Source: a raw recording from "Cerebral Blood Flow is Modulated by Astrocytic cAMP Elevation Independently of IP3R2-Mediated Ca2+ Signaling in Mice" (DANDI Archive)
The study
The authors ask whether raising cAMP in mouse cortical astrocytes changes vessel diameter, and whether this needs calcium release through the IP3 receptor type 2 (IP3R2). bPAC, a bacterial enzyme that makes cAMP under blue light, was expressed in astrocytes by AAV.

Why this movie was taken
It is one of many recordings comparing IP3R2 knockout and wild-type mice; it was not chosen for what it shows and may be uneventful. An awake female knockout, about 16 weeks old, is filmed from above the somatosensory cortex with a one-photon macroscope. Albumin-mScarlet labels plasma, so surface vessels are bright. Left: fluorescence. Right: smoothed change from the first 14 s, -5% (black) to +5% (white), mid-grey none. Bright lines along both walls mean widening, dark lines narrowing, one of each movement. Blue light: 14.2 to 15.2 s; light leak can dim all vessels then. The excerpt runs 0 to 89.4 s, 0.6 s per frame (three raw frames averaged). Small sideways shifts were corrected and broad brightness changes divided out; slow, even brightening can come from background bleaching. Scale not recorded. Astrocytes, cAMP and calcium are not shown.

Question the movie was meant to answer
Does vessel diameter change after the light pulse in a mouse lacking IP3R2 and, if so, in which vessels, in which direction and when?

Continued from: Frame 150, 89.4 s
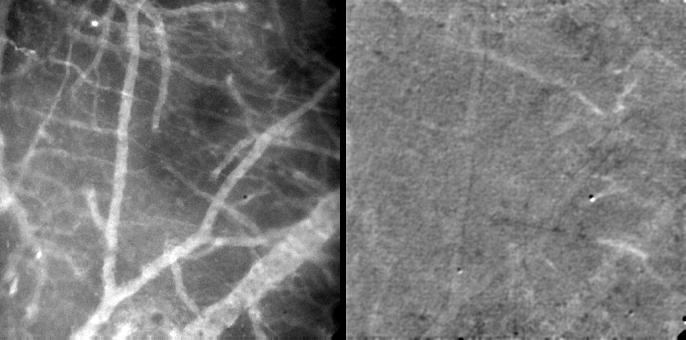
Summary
Smooth muscle sets arterial diameter, and neurons, arousal and astrocyte endfeet adjust it. Here bPAC should raise astrocytic cAMP without IP3R2 calcium release, although neither signal was imaged. Labelled plasma outlines a presumed arterial tree, a presumed draining vein and fine crossing vessels.

The tree was already swinging about every 3 s before the light, between roughly 7% narrower (3.6 s) and 7% wider (11.4 s) than its pre-light mean, and was narrowed at 13.8 s. After the pulse (14.2 to 15.2 s) it widened from 15.6 to 18.0 s, peaking at about 11% at 17.4 s, was back at baseline at 18.6 s and was about 8% narrow at 19.8 s. Swings continued, with the widest state, about 14%, at 39.6 s, a third widening of 8% at 48.6 s, and the deepest narrowing, about 9%, at 63.6 s. By 89.4 s it was about 3% narrow.

Opposite walls moved together and fixed spots in the tissue stayed sharp, so these are probably real calibre changes. Changing muscle tone probably drives them; passive stretch by blood pressure may add to it, as large reversals took only 1 to 2 s. The vein's width changed little and showed no paired wall movement. Fine vessels alternated bright and dark, probably as plasma and red cells passed.

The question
The movie answers this partly. The presumed arteries, mainly the two long branches and trunk, widened briefly from 15.6 to 18.0 s, just after the light. That widening was larger than every pre-light swing and was exceeded only once later, at 38.4 to 39.6 s, without light. A transient light response is therefore plausible but not proven by this recording. Another recording of the same mouse supports it: its arteries widened from the light to a peak of 15 to 21% at 18.0 s, beyond anything else in that recording. Two wild-type recordings showed no comparable widening, but their vessels were blurrier and of uncertain type, so they are a weak comparison.

No sustained dilation or constriction followed: mean diameter stayed within about 3% of baseline from 19 to 89.4 s, and small slow effects cannot be excluded. The presumed vein did not clearly change diameter. Blue light alone can dilate arterioles without an opsin [PMC5290324], and the flash may rouse the mouse, so without a no-bPAC control or proof that cAMP rose, the cause stays open. The movie cannot test whether IP3R2 matters beyond showing that arteries can dilate without it.

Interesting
1. The presumed vein brightened diffusely about 1.2 s after arterial widenings, often as the arteries narrowed (57.0, 60.0, 72.0 s). A blood-volume wave reaching the vein, or shared pressure, could cause this. Confidence in the delay is moderate to high, and in its cause low. Recording heartbeat and breathing with fast arterial and venous measurements would separate these.

2. Plasma-rich and red-cell-rich stretches in the fine crossing vessel moved away from the vein (63.6 to 70.2 s, 87.0 to 89.4 s), and brightness farther from the vein lagged that nearer it over the movie as a whole. It may therefore drain elsewhere. Confidence in direction is moderate, since each passage spans few frames. Line scans with labelled red cells would measure flow.

3. The thin arteriole-like vessel led the main tree by about 0.2 s throughout, recovering first at 64.8 and 69.6 s, while the trunk trailed slightly. In other work, dilation evoked by sensory input spreads from arterioles back to pial arteries [PMC7481125]; something similar may happen spontaneously here. Confidence in the lead is moderate, because it is shorter than one frame, and in the mechanism low. Faster simultaneous diameter and smooth muscle calcium imaging at both sites would test it.

